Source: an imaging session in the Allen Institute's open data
# Running doubles responses in deep V1, and small eye shifts reshuffle them in upper LM

For an hour a mouse watched eight photographs flash by, with nothing to do and nothing to earn. It ran for the first seven minutes, mostly rested for half an hour, ran for another quarter of an hour, and rested again. That schedule separates the effect of running from the effect of passing time.

Two groups of excitatory neurons were recorded together. Deep in primary visual cortex (V1), nearly every picture-driven cell gained from running, and the population's response doubled in both runs. Cells in the upper layers of the neighbouring lateromedial area (LM) also gained, less consistently, and nearly half of those that responded depended on exactly where the eye was pointing. Fewer V1 cells did. That is unexpected, because the higher area is supposed to be the more tolerant of small shifts of the image.

## The circuit and the experiment

V1 receives the retina's signals through the thalamus. Its deep pyramidal cells gather input from across the cortical column, and many send the result out of the cortex. LM is one of V1's main cortical targets and is often compared with the primate second visual area. Its upper layers pass signals on to other areas and back to V1.

Two-photon imaging of the calcium indicator GCaMP6f followed 55 cells at a depth of 371 µm in V1, probably upper layer 5, and 146 cells at 185 µm in LM, in layer 2/3, about 11 times a second. The sites differ in both area and depth, so no contrast between them can be assigned to either alone.

The mouse, a five-month-old male, had been trained to lick when a repeating picture changed. In this session of the Allen Institute's Visual Behavior series the spout was withdrawn, and the pictures were ones it had met in only one earlier session. Each flash lasted 250 ms and was followed by 500 ms of grey. The picture changed 353 times, typically every nine seconds, and 173 flashes were left out. Five minutes of grey came before and after. A 30-second film, shown ten times, closed the session.

The flashes reliably drove 32 of the V1 cells (58%) and 55 of the LM cells (38%). About two thirds of these driven cells answered only one of the eight pictures. Below, a response is the rise in a cell's fluorescence for its best picture, beyond the glow of the surrounding axons and dendrites, the neuropil.

## Deep V1 doubles its response, and a walk is enough

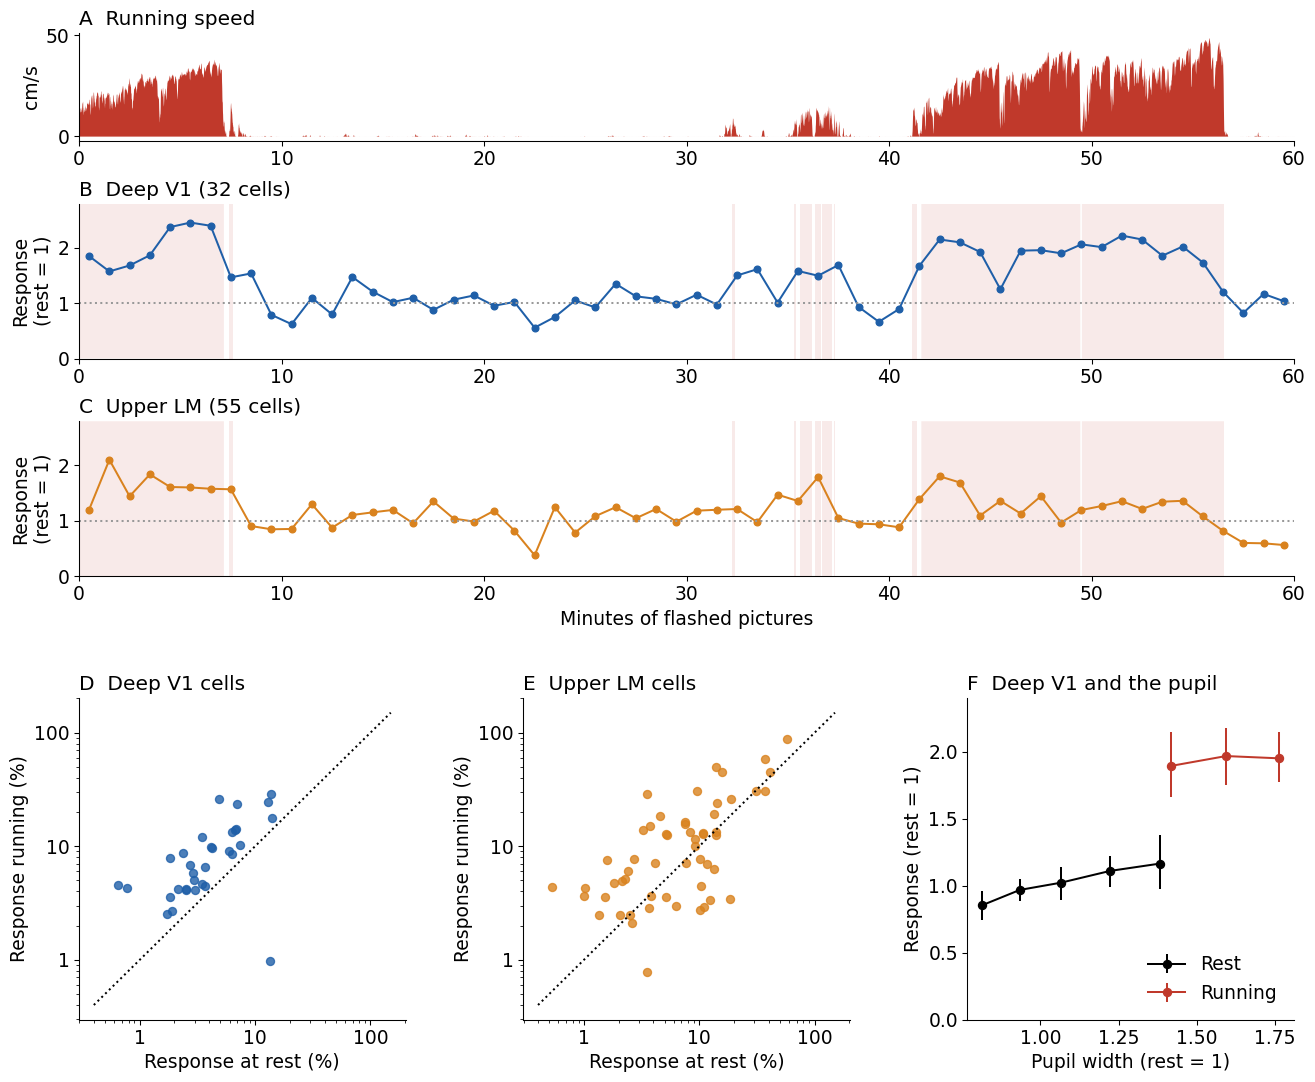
Of the 32 driven V1 cells, 31 responded more strongly during running, by a median factor of 1.9 (panel D). The exception was nearly silenced. With rest set at 1, the population response was 2.03 in the first run, 0.99 in the long rest, 1.93 in the second run and 0.99 in the final rest (panel B, running shaded). The cells mostly kept their preferences: 28 had the same best picture in both states.

The gain levelled off at low speed. Fidgeting or shuffling below 5 cm/s already gave a level of about 1.6, walking at 5 to 15 cm/s gave 1.85, and running above 35 cm/s gave 1.96. Arousal, as shown by the pupil, accounted for only part of it. In the resting mouse, responses climbed from 0.85 with the narrowest pupils to 1.17 with the widest. Running with a pupil of almost that same width gave 1.89 (panel F). The eyelids also opened about a third wider during running. In the rare resting moments when they approached that opening, responses reached about 1.5, so locomotion cannot be fully separated from wide-eyed alertness.

Running amplified most of these cells without driving them by itself. During a minute and a half of running in front of the grey screen, their median fluorescence changed by only 0.1%.

LM cells were less unanimous (panel E). Their median gain was 1.4, with 36 of 55 rising and 19 falling. Allowing for slow trends and eye position, only five fell reliably, and the median gain, 1.6, was not clearly below V1's. Cells identified as responsive at rest gained only 1.1-fold on other trials, while those identified during running gained 2.1-fold. In V1 both groups doubled. Running thus seems to change which LM cells respond best, whereas it scales up one V1 population.

Both populations became more informative. A single flash could be identified among the eight pictures from the V1 cells 56% of the time at rest and 80% during running. For the larger LM sample the figures were 66% and 80%.

Better coding during running is known across mouse visual areas (Christensen and Pillow, 2022). So is the dependence on context: in the upper layers of V1, running raises excitatory activity during visual stimulation far more than in darkness (Pakan et al., 2016). The probable cause here is a change of state that reaches the whole local circuit, through neuromodulators or the thalamus, and is fully engaged at walking pace.

## The extra V1 activity comes late in each flash

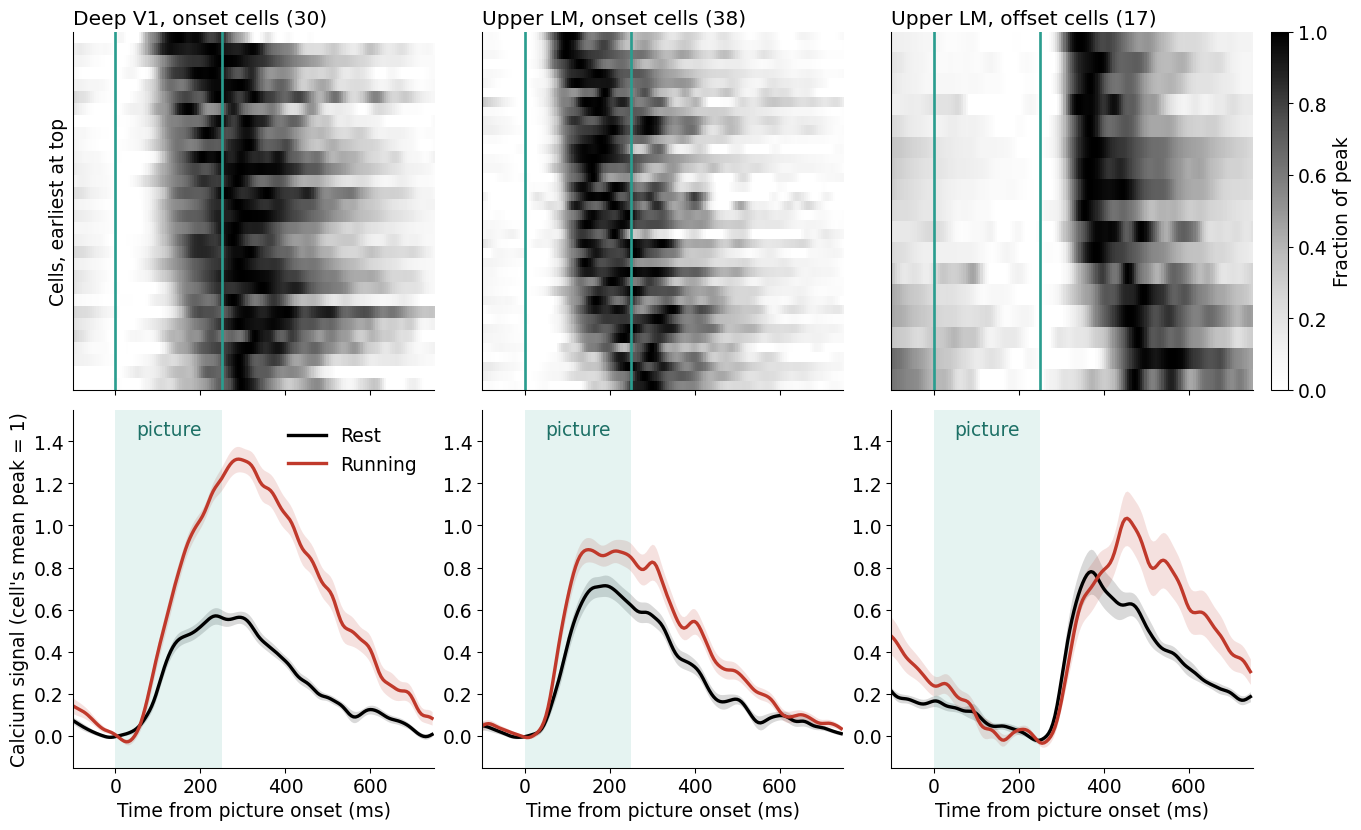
The V1 signal built up more slowly than that of the area it feeds. Among cells that answered picture onset, the calcium signal reached half its height at a median of 130 ms in V1 and 100 ms in LM. It peaked at 290 ms in V1, after the picture had gone, and at about 205 ms in LM. Much of the lag reflects a longer climb: the V1 signal began only about 15 ms later, too small a gap for calcium to show which site fires first.

Running acted most on the slow part. At about 110 ms, the V1 signal was 1.7 times its resting size. The further rise between then and 290 ms was 3.0 times its resting size (95% interval 2.3 to 3.9). At rest the signal levelled off while the picture was still on the screen; during running it kept climbing. In LM, running enlarged the first rise 1.5-fold, and little further rise followed in either state.

Calcium accumulates while a cell fires, so a climbing signal suggests continued firing and an early peak suggests a brief burst. Electrical recordings show that V1 neurons shift from transient to sustained responses during locomotion, possibly because thalamic cells shift from bursts to steady firing (Horrocks et al., 2024). The deep cells here fit that account, and the LM onset cells largely do not. Slower calcium handling in the deep cells could contribute to the difference between sites, though it would less easily explain a change of shape within the same cells.

## A separate set of LM cells reports that a picture has gone

Seventeen of the 55 driven LM cells (31%) stayed quiet while their picture was shown and fired when it disappeared (right column above). They reached half height a median of 70 ms after the screen returned to grey. Only 2 of the 32 driven V1 cells behaved this way.

These offset cells were selective for particular pictures, and 12 of the 17 favoured one of just two. A single LM cell had clear responses of both kinds, and to different pictures, though a small offset response could hide in the tail of an onset response. The offset cells were not anticipating the next flash by keeping time. When a flash was omitted, their activity at the usual moment fell to about a tenth of normal.

Upper LM thus announces a picture twice, largely through different cells. A likely mechanism is contrast reversal. When a dark patch gives way to grey, that part of the retina sees brightening, so removing a picture resembles showing its negative. A cell that needs a particular arrangement of light and dark would answer only one of the two transitions. Rebound from picture-specific inhibition is an alternative. With only one flash duration, a fixed long delay from onset cannot be strictly excluded either.

## Small shifts of the eye change which LM cells answer

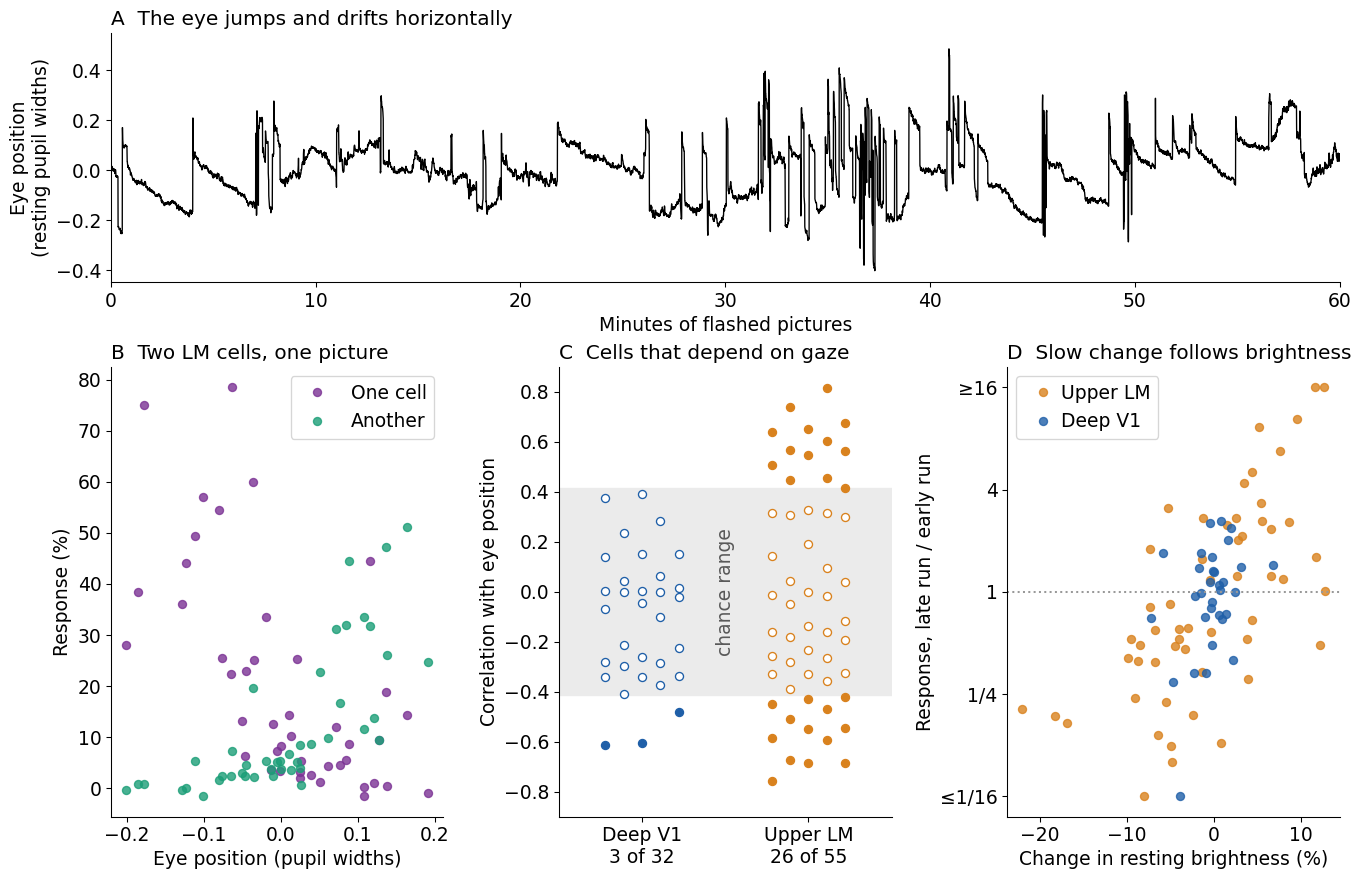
The mouse's eye did not hold still. It jumped sideways and then often drifted back over minutes (panel A). The movements were modest: for 80% of flashes the pupil's centre lay within a span of about three tenths of its own resting width.

That was enough to reshape the LM response. In 26 of the 55 driven cells, response size depended on horizontal eye position, after allowing for running, pupil size, elapsed time and sideways brain movement (panel C). Eye records shifted in time never produced more than three such cells. The typical affected cell responded 2.1 times more strongly at one end of the range than at the other, and the pattern across cells repeated in separate halves of the trials (correlation 0.84).

Thirteen cells favoured one direction and thirteen the other, so the population average hid the effect. The two cells in panel B preferred the same photograph. As the eye moved across its range, one fell fivefold while the other grew about ninefold. The cells' resting brightness did not follow the eye, which argues against eye movements simply tugging them out of focus.

The likeliest cause is that the eye slides particular edges into and out of each receptive field. A recent preprint similarly attributes much of the response variability in marmoset V1 to small eye movements (Ressmeyer et al., 2026). A signal about eye position that scaled a cell's whole output would instead affect all its pictures alike. Here the dependence for one picture only weakly predicted that for another (correlation 0.1 to 0.4, depending on the responses counted), but too few cells answered several pictures to exclude such a signal.

Deep V1 also depended on the eye, a little over half as steeply; 3 of 32 cells were clear cases and a few more were borderline. Its signals were noisier, but the gap remained among the cells with the most repeatable responses: 2 of 12 in V1 against 19 of 31 in LM. One guess is that deep cells pool over many upper-layer cells with different receptive fields. Such pooling would give tolerance to position, and might also explain their slower responses and the scarcity of pure offset cells. A plainer possibility is that the two sites viewed parts of the pictures with different amounts of fine detail.

## An hour of repetition does not wear V1 down, and LM's apparent turnover is suspect

The pictures were still fairly new, and each was flashed more than 500 times, so responses might have been expected to wear down. In deep V1 they did not. The median cell's response in the second run was 1.01 times that in the first, although about three cells in ten changed more than twofold, up or down. Had the session ended during the long rest, the halving at minute seven could have passed for habituation.

LM seemed to reorganise. Between the two runs, 20 driven cells fell to less than half and 17 more than doubled, with a median ratio of 0.68. Much of this is probably optical. Cells whose responses grew had also become brighter at rest on the grey screen, and cells that faded had dimmed (rank correlation 0.65; panel D above). Resting brightness changed by a median of 5% in LM and 1% in V1, and in LM it changed steadily through the session. That is what a focal plane creeping through the tissue would produce. Real plasticity may lie underneath, but this session cannot demonstrate it.

## Over seconds, some cells weaken and others build up

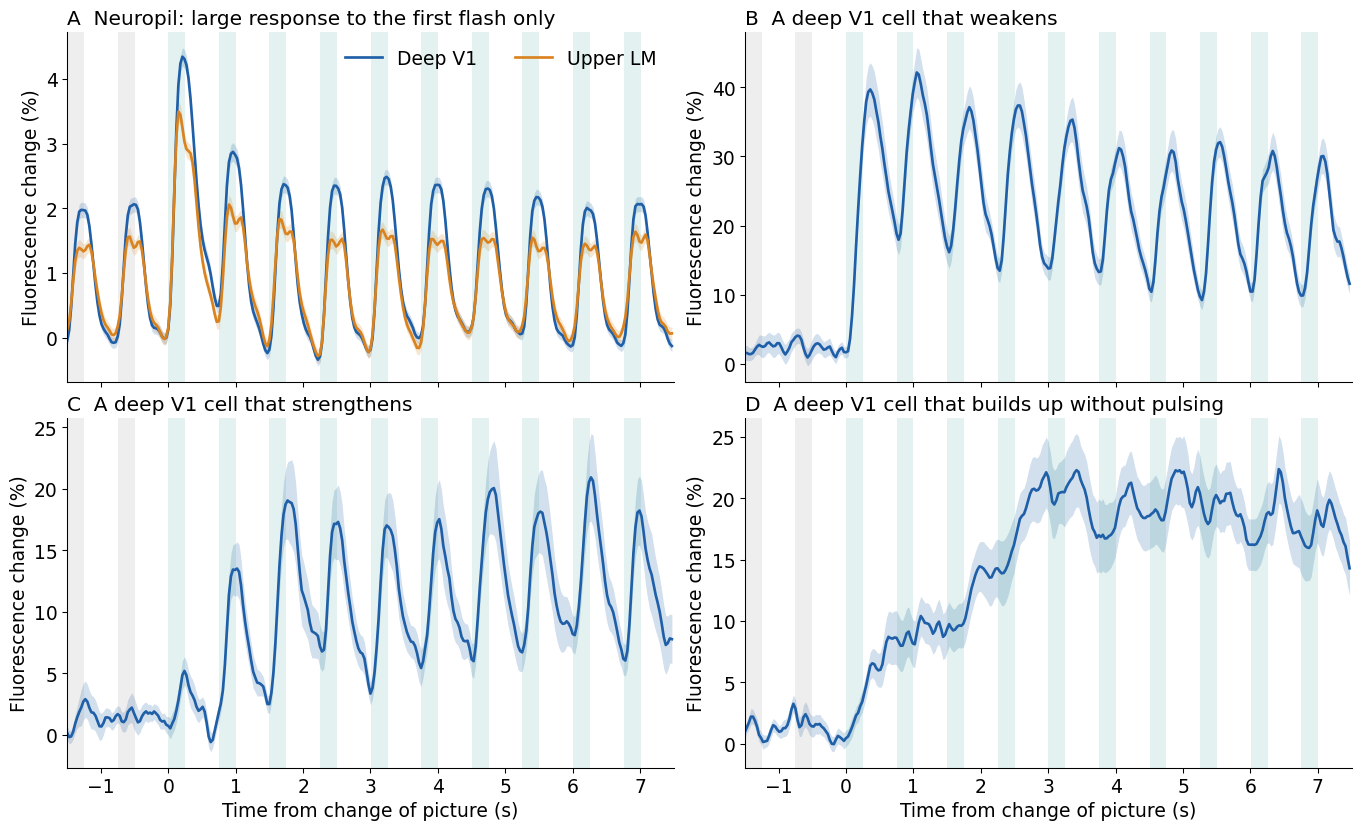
A change of picture produced a sharp signal in the neuropil at both sites (panel A; green bars mark the new picture). The first flash evoked 1.9 times the settled response in V1 and 2.1 times in LM. The second, measured from its own raised starting level, evoked only 1.1 times. This happened with no reward at stake.

The well-driven cell bodies adapted more gently. By the sixth to tenth flash, the median LM cell retained 71% of its first response, with 14 cells reliably weakening and 3 strengthening. The median V1 cell retained 88%, not reliably different from no change; six cells weakened (one is in panel B) and five strengthened. These figures depend on the measure. Allowing for the fading calcium of the previous flash raises them to about 85% in LM and 120% in V1, and leaves little reliable weakening in V1. Estimates of firing that emphasise abrupt calcium events lower them to 50 to 65% at both sites. All three measures show net weakening in LM and strengthening in some V1 cells.

The strengthening could be large. The cell in panel C barely noticed the arrival of its picture and responded three times as strongly to later flashes. In four of the five such V1 cells, the growth held even on flashes that began from baseline, so leftover calcium is an unlikely explanation. Eight further V1 cells, outside the driven group, were selectively active during one picture's sequence with little locking to individual flashes. The one in panel D took about three seconds to reach its plateau.

The neuropil's one-flash surge probably reflects inputs that have been rested since the picture last appeared, together with many weakly driven cells. Opposite forms of adaptation are known in V1, where inhibition from parvalbumin cells promotes depression and a subset of somatostatin cells promotes sensitisation (Heintz et al., 2022). A similar balance could let some cells signal that a picture is new while others signal that it is still there. During a missing flash only 3 of all 201 cells showed a small rise, but the next flash drove the neuropil about 1.4 times as strongly as usual, as rested inputs would.

## Deep V1 stirs before the wheel moves

The mouse moved the wheel 58 times after at least five seconds of stillness. Nearly all of these were fidgets, and only four led straight into locomotion. Deep V1 activity began to rise a little under a second beforehand, by about 1% of its fluorescence, and was above baseline just before 47 of the 58 movements. LM was above baseline before 27, as chance would give. Ten of the 55 V1 cells were reliably activated as the movement unfolded, and none was suppressed. The rise also preceded the 11 movements made in front of a grey screen, so it did not require pictures.

This need not be a motor plan. Eye movements, pupil dilation and slight brain motion also began in that second, making the wheel a late sign of an arousal already under way. That arousal probably excites the deep cells more uniformly than upper LM, where the few affected cells went in both directions.

## The cells that the pictures missed

The film, which the mouse watched at rest, clearly drove 26 V1 cells and 34 LM cells; counting faint responses raises these to about 40 and 80. In LM, answering the pictures was no guide to answering the film. It clearly drove 18% of the picture-driven cells and 26% of the rest, although the shifting focus may have exaggerated this independence.

Ten V1 cells (18%) and 59 LM cells (40%) had no clear response to any picture or to the film. They were not dead: 66 of these 69 produced at least ten clear calcium transients. Most showed a faint dependence on the picture, too small to separate from the surrounding neuropil. Since most driven cells answered just one picture in eight, many of the others probably never met a suitable stimulus.

At least one V1 cell preferred no picture at all. Its fluorescence sat 1 to 2% above baseline when the mouse rested before the grey screen, and averaged 29% when the mouse ran there. Once the flashes began it fell to 3%, though the mouse kept running, and thereafter each flash tended to push it down. It behaved as if excited by locomotion and inhibited by visual contrast, among neighbours that needed both to respond fully.

## What this session suggests

In this one mouse, movement raised responses at both sites, most uniformly in deep V1, whose population response showed no decline over an hour. An upper LM cell's response was faster, tied to either the arrival or the departure of a picture, and often sensitive to eye position, probably through the picture's exact place on the retina. The usual expectation of growing tolerance from V1 to higher areas did not hold for this pair of sites. My guess is that layer matters here as much as area. Recording both depths in both areas, with mapped receptive fields and deliberately shifted pictures, would test that.

